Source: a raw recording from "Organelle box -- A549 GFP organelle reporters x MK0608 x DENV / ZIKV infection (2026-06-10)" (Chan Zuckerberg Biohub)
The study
Live human A549 lung adenocarcinoma cells carrying one GFP organelle marker and one mCherry virus reporter were left uninfected or infected with the matching virus, with the antiviral MK-0608 (described as blocking viral genome replication) or its solvent DMSO.

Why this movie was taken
It is one field of well D2 (16 fields): dengue virus plus 30 uM MK-0608. Comparison wells with the same marker are uninfected with DMSO, uninfected with MK-0608, and infected with DMSO. Nobody chose this field for what it shows. Top left: GFP-TOMM20 (mitochondrial outer membrane), maximum projection that may not span the whole cell depth. Top right: label-free phase, one plane. Bottom left: mCherry pAL40, a dengue infection sensor; from general knowledge, not the record, such sensors are anchored in the endoplasmic reticulum and move into the nucleus when the viral protease cuts them. Bottom right: merge, GFP green, mCherry magenta. Spinning-disk confocal, 0.352 µm per pixel; 4 frames at 0, 6, 12 and 18 h after the first, filming having begun a few hours after virus was added (dose not given). Cells can move, divide or detach unseen between frames. Display gamma 0.7, bright parts can saturate; no bleaching, drift or focus correction.

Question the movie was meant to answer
With virus and MK-0608 both present, do the sensor's location and the mitochondria change over 18 h, and in which cells?

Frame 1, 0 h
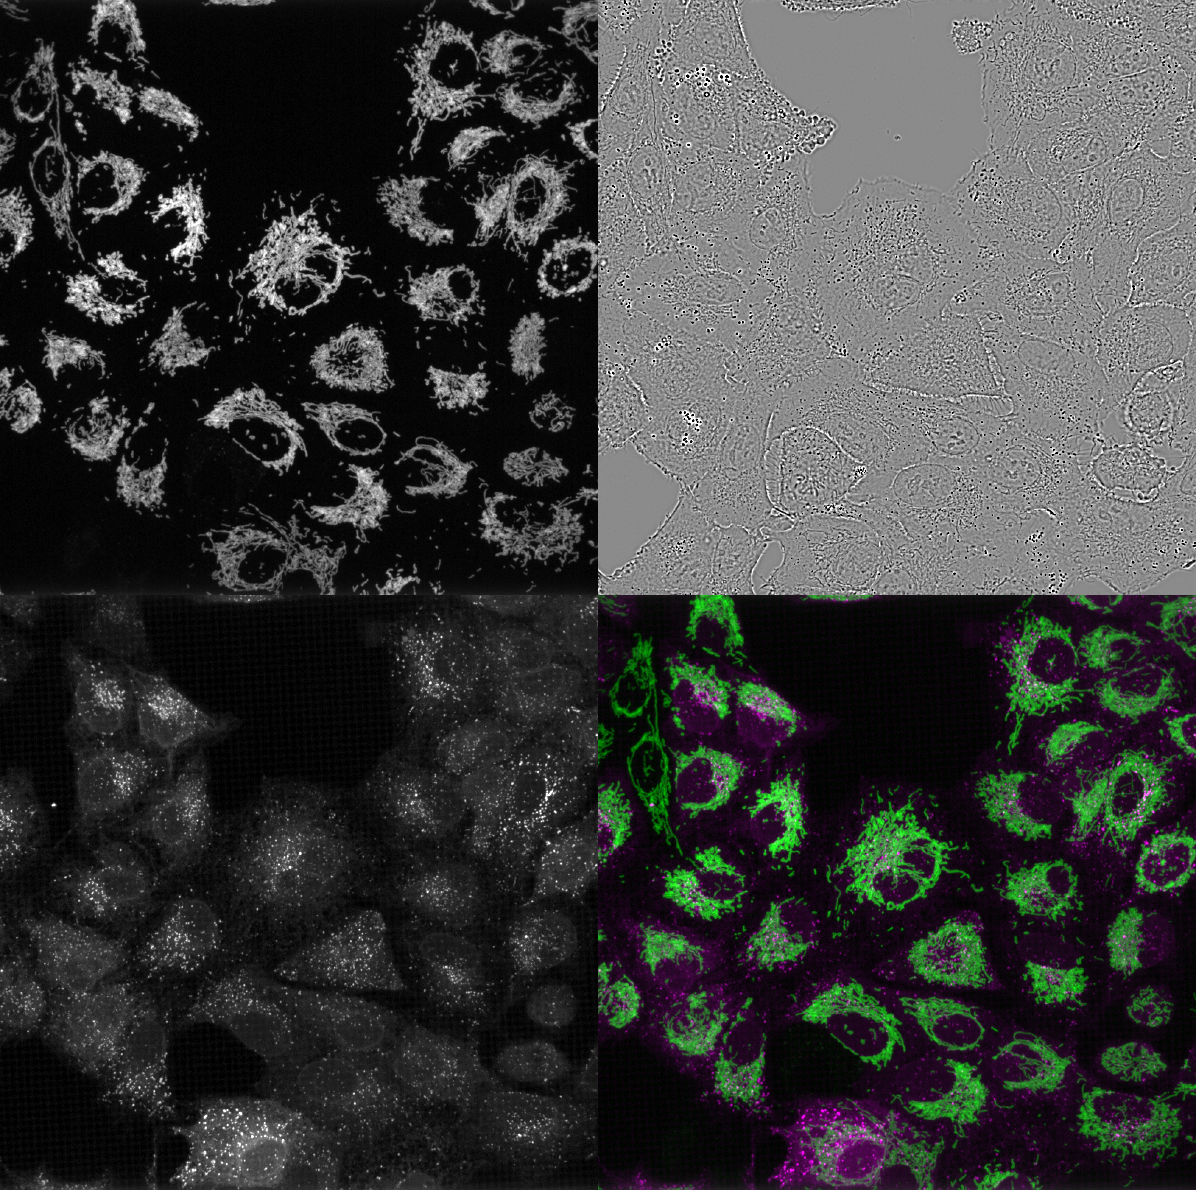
These A549 epithelial cells report dengue infection through an mCherry sensor that is probably tethered in the ER and sends its fluorophore to the nucleus when the viral NS2B-NS3 protease cuts it. Dengue translates its genome at the ER and then copies it with the NS5 polymerase. MK-0608, a nucleoside analogue, should stop that copying, although incoming genomes could still yield a little protease. GFP-TOMM20 outlines mitochondria, which dengue has been reported elsewhere to elongate or fragment; in A549 cells its protease shortens them by cutting mitofusins (PMC4696832).

A few hours into exposure, the cells form a spread, mostly joined layer with open gaps. Their mitochondria form tubular networks beside or around the nucleus, with short separate pieces toward the edges, so most networks look intact. The sensor is a dim cytoplasmic haze with thin rims around some nuclei, as expected if it sits in ER continuous with the nuclear envelope, plus perinuclear puncta that may be lysosomes holding acid-resistant mCherry. Nuclei are about as dim as the haze beside them, as in uninfected wells. The brightest cell, at the lower edge, has a visible nucleus, but it is no brighter than the cell's own perinuclear cytoplasm, which points to high expression and not to cleavage.

Expression also limits who can report: two slender cells carry TOMM20 but almost no sensor, and one cell visible in phase lacks nearly both. Their infection status would be invisible here.

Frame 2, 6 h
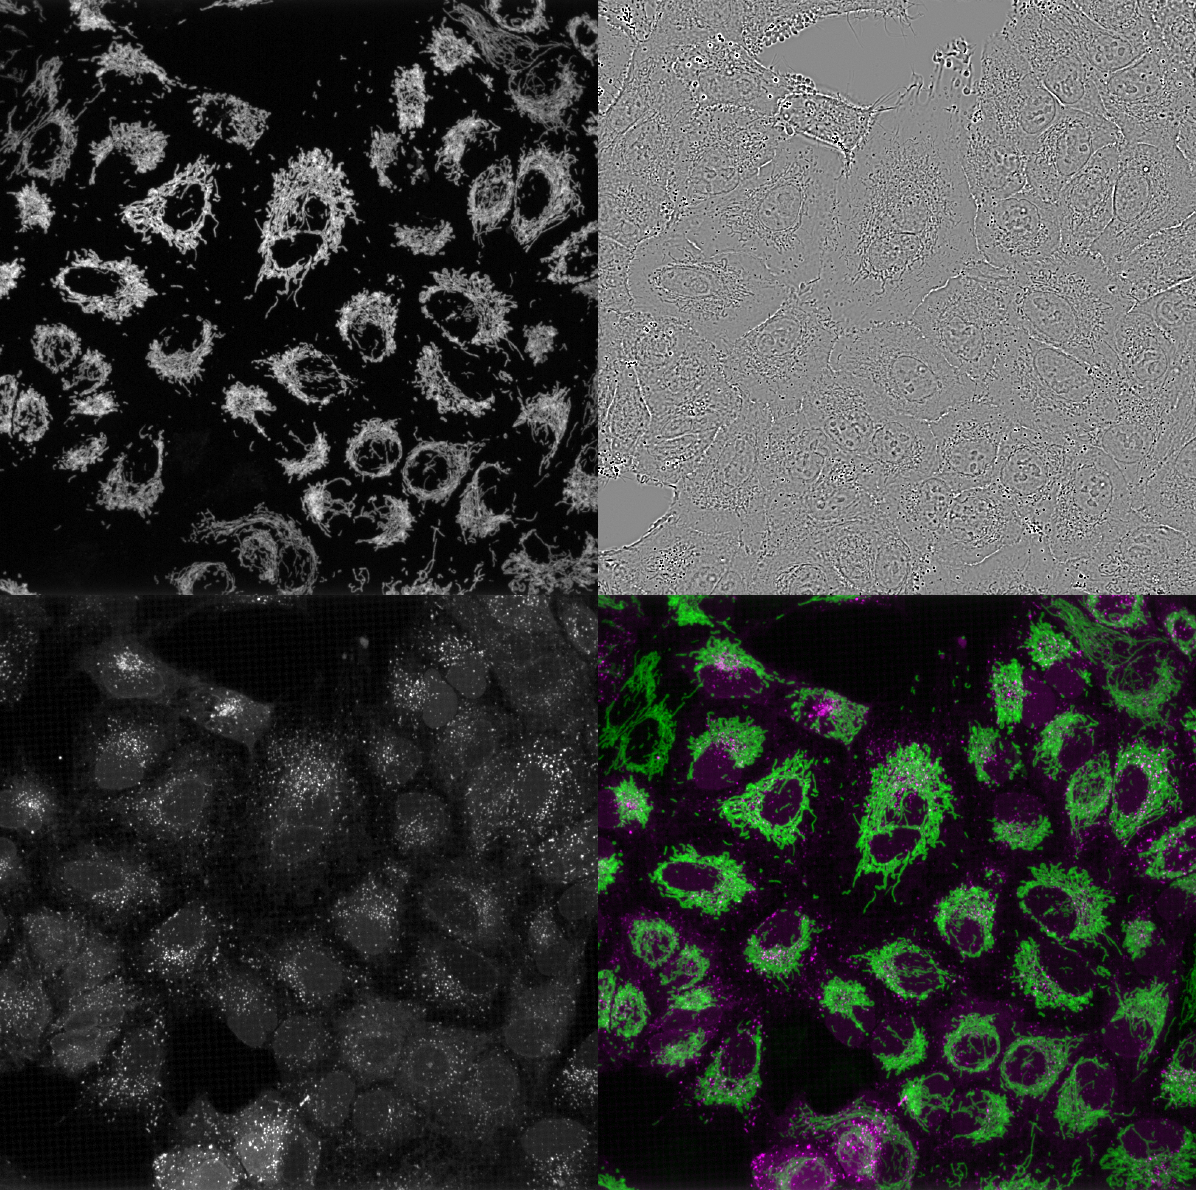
The epithelial layer is closing its gaps: cells have spread and migrated into the upper opening, and the open area in the field has fallen by about two thirds. The large central cell, with two nuclear spaces outlined by its mitochondria, has elongated toward that edge. Cells have also divided between frames. In the left-hand group two cells have become four tightly apposed ones, and the single cell lacking nearly both markers has probably become two. No mitosis was caught, but these close pairs stand where one cell stood.

The sensor still mostly gives puncta beside nuclei, with more nuclei standing out as smooth, faintly filled discs. This could be slight protease cleavage, but also freely diffusing mCherry or uncut sensor in thick regions, because uninfected cells have faint nuclei too. None shows strong nuclear gain. In two infected fields given DMSO many nuclei are already brightly filled at this time, so conversion here looks delayed, as expected if MK-0608 limits genome copying. Two bright neighbours occupy the lower edge where one stood; they may be daughters, and their labelled nuclei are not evidence of spread.

TOMM20 still marks tubular networks reshaped around nuclei, without widespread fragmentation or collapse. This says little about inhibition, because networks are also largely tubular in the untreated infected cells.

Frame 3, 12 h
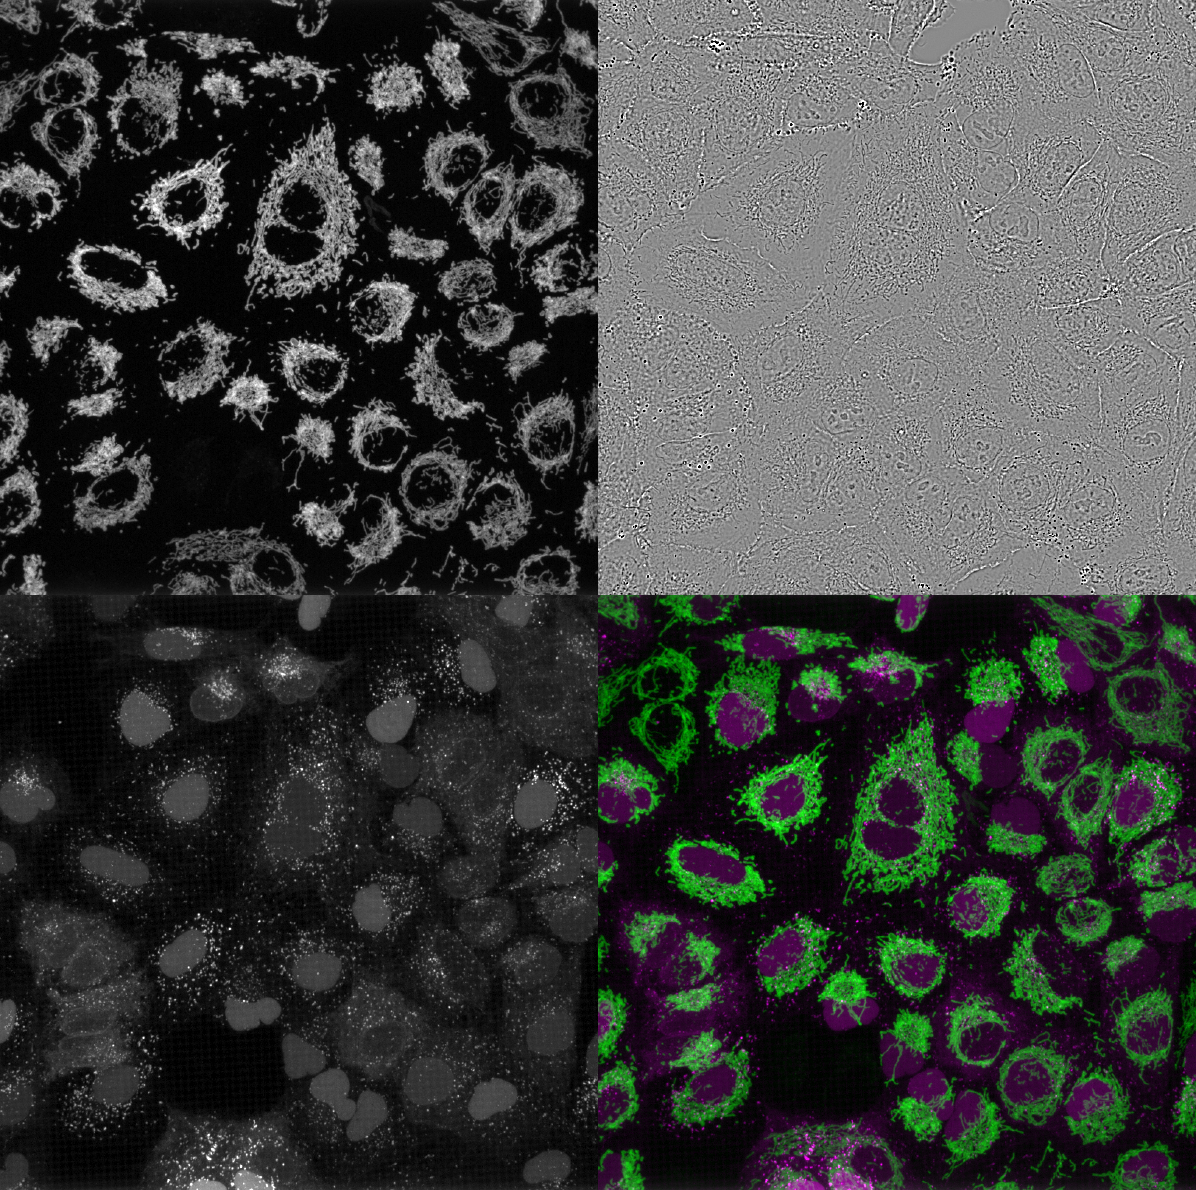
Many cells have now moved the sensor into their nuclei, so the dengue protease is probably active despite MK-0608. Smooth nuclei stand out in the upper left, centre and low cluster, while the surrounding haze has dimmed and puncta persist. In two tracked left-hand cells the nuclei have roughly doubled in brightness since 6 h and are now about four times as bright as nearby cytoplasm. That shift from cytoplasm to nucleus favours cleavage over higher expression alone. So many cells changing within 6 h fits the original inoculum better than spread, through incomplete inhibition or translation of incoming genomes. Uninfected cells given MK-0608 show no such shift in the one field compared, which argues against a drug effect.

The response is uneven: a left-hand group and several cells to the right keep reticular cytoplasmic sensor with darker nuclei, as expected of uncut ER-bound reporter, and two cells by the remaining gap have rimmed, only faintly filled nuclei. The large binucleate cell is intermediate: both nuclei are evenly but weakly filled, level with their surroundings and about half as bright as converted neighbours, so it may be starting to convert. The dark patch at lower left-centre holds cells in phase that lack both markers, so their infection is unreadable.

TOMM20 still marks tubular networks in cells with and without nuclear sensor, so no gross mitochondrial change accompanies cleavage. The layer has nearly closed its gaps. Infected DMSO fields had converted widely by 6 h, so suppression looks partial: protease activity is delayed, not prevented.

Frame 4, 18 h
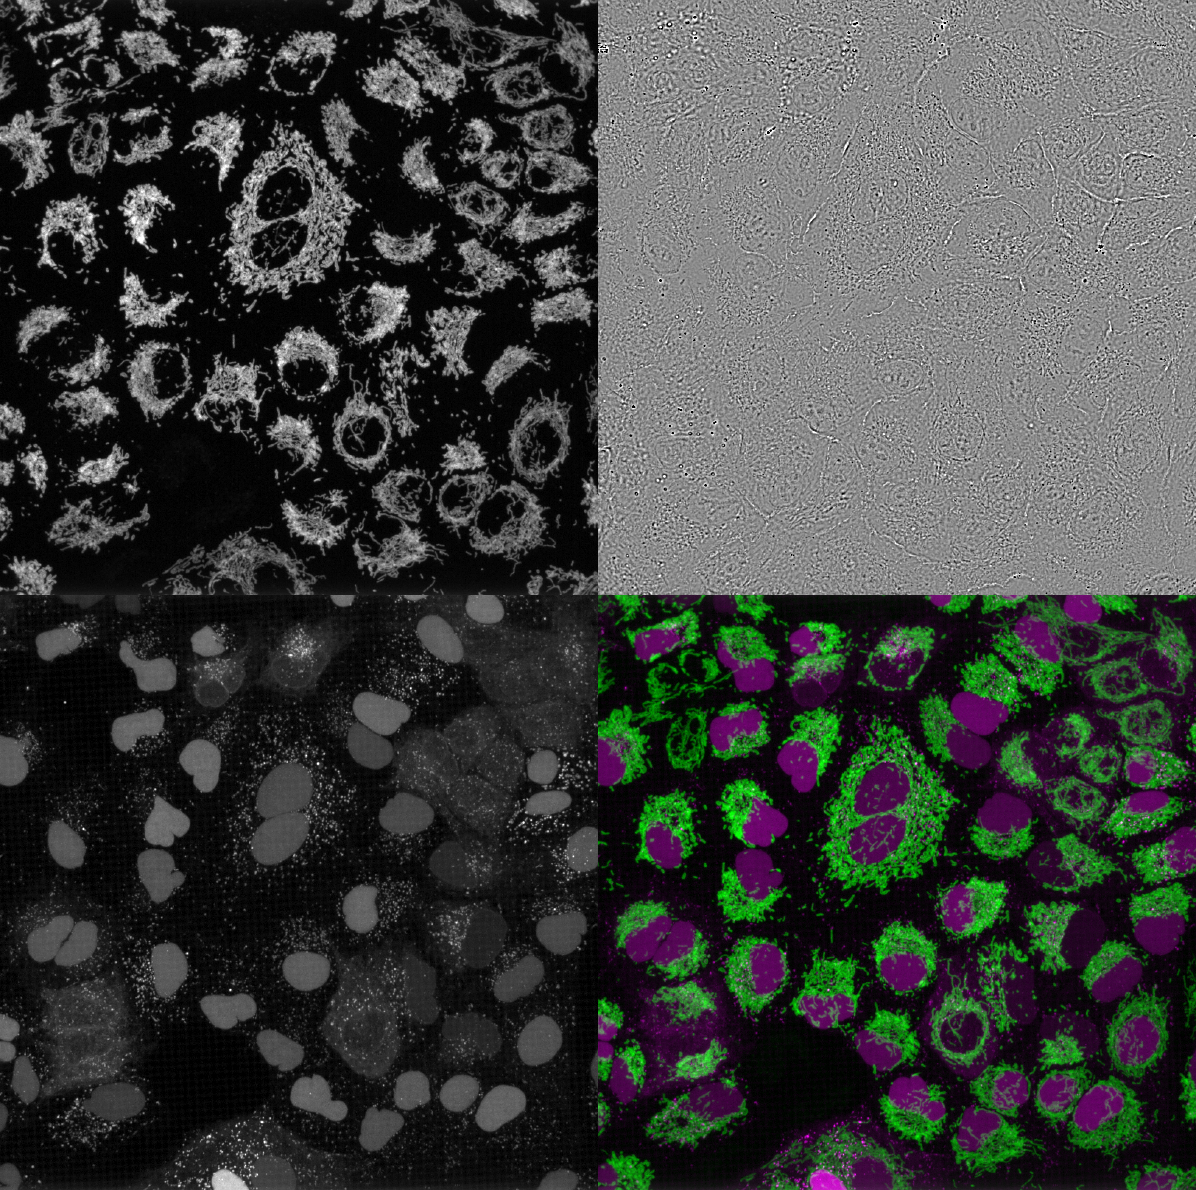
Sensor conversion has spread to most readable cells, so protease activity apparently keeps accumulating despite MK-0608. Both nuclei of the large binucleate cell, faint at 12 h, have more than doubled in brightness together. In the left-hand group, the upper pair, daughters of one cell, converted together to matching brightness, while the lower pair, daughters of its neighbour, both held out. Slow protease build-up after original entry could explain these late converters, but so could a second round of infection. Other holdouts are a right-hand cluster, one lower-central cell and two cells at the former upper gap; all keep cytoplasmic sensor and darker nuclei, suggesting little or no cleavage.

Both states pass through division. Two converted cells, one in the low cluster and one at the right, have each been replaced by two filled nuclei of about half the area, and the two holdouts beside the latter have become four. Conversion therefore does not stop these cells from cycling.

My 12 h reading of no gross mitochondrial change needs a small qualification. Two left-central converted cells have probably gone from mitochondrial rings to one-sided crescents against indented nuclei. Flaviviruses gather ER into large perinuclear compartments elsewhere (PMC10754076), which might press there, but crowding could too; one holdout shows a crescent, and so do uninfected cells. TOMM20 stays tubular, without widespread fragmentation, and the top gap has closed without obvious cell loss.

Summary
These A549 cells carry an mCherry dengue sensor, probably ER-anchored, that sends its fluorophore to the nucleus when the viral NS2B-NS3 protease cuts it. MK-0608 should block genome copying but not translation of incoming genomes or cutting by protease already made. At 0 h the sensor was mostly cytoplasmic haze with puncta, and even the brightest cell's nucleus was no brighter than its cytoplasm. At 6 h more nuclei were faintly filled, a change too small to assign to cleavage. By 12 h many nuclei were strongly labelled while their cytoplasm dimmed, as expected if protease cut the anchored pool; the large binucleate cell was only faintly filled. By 18 h most readable cells had converted, including both its nuclei, though a few groups held out. Meanwhile the cells closed the upper gap and divided, before and after conversion, without obvious death. Mitochondria stayed tubular. By 18 h many lay as one-sided crescents, some beside indented nuclei, though crescents were also present at 0 h and in uninfected wells.

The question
Largely answered for the sensor. Its location clearly changed: 12 and 18 h show nuclear gain with cytoplasmic loss in most reporting cells, against little at 0 and 6 h. The exceptions at 18 h are a right-hand cluster, the lower pair of the left-hand group, one lower-central cell and two cells at the former upper gap; some neighbours have only dimly filled nuclei. Cells lacking sensor cannot be scored. Mitochondria were repositioned in some cells but did not widely fragment or collapse, and holdouts look broadly similar. One uninfected field with MK-0608 shows no nuclear shift over 18 h, so the drug alone is an unlikely cause. Two infected DMSO fields were widely converted by 6 h and had few holdouts by 18 h, while a second field of this well followed the slower course seen here. MK-0608 therefore probably delayed protease activity by about one 6 h interval without preventing it. That rests on one well per condition, and the infected DMSO fields were sparser.

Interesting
First, unconverted cells sit in adjacent groups at 18 h, and the left-hand group links this to lineage. Its four cells came from two between 0 and 6 h; by 18 h one sister pair had converted equally and the other pair had not. The right-hand cluster likewise grew from two cells to four between 12 and 18 h. Sisters may inherit the same infection, or lack of it, or the same protease or sensor level; local interferon protection is less able to explain opposite outcomes in touching pairs. The grouping is clear, the cause unknown. Lineage tracking at shorter intervals, with NS3 and interferon-response staining, would separate these.

Second, the binucleate cell converted late, yet its two nuclei filled to similar levels at 12 and 18 h. Shared cytoplasm explains the matching; the delay might reflect a large volume diluting protease, or later infection. This is one cell, so confidence is low. Conversion time could be compared with cell size and viral RNA across all fields.

Third, several converted nuclei are lobed or notched at 12 and 18 h, with mitochondria gathered on one side in some. Lobed nuclei are also common in the infected DMSO fields, which are less crowded, so crowding alone is a poor explanation. Viral ER compartments or a displaced centrosome region could press there, but nuclear sensor also makes outlines easier to see. Confidence is low to moderate. A DNA dye in all four wells, with ER, double-stranded RNA and centrosome stains, would test this.

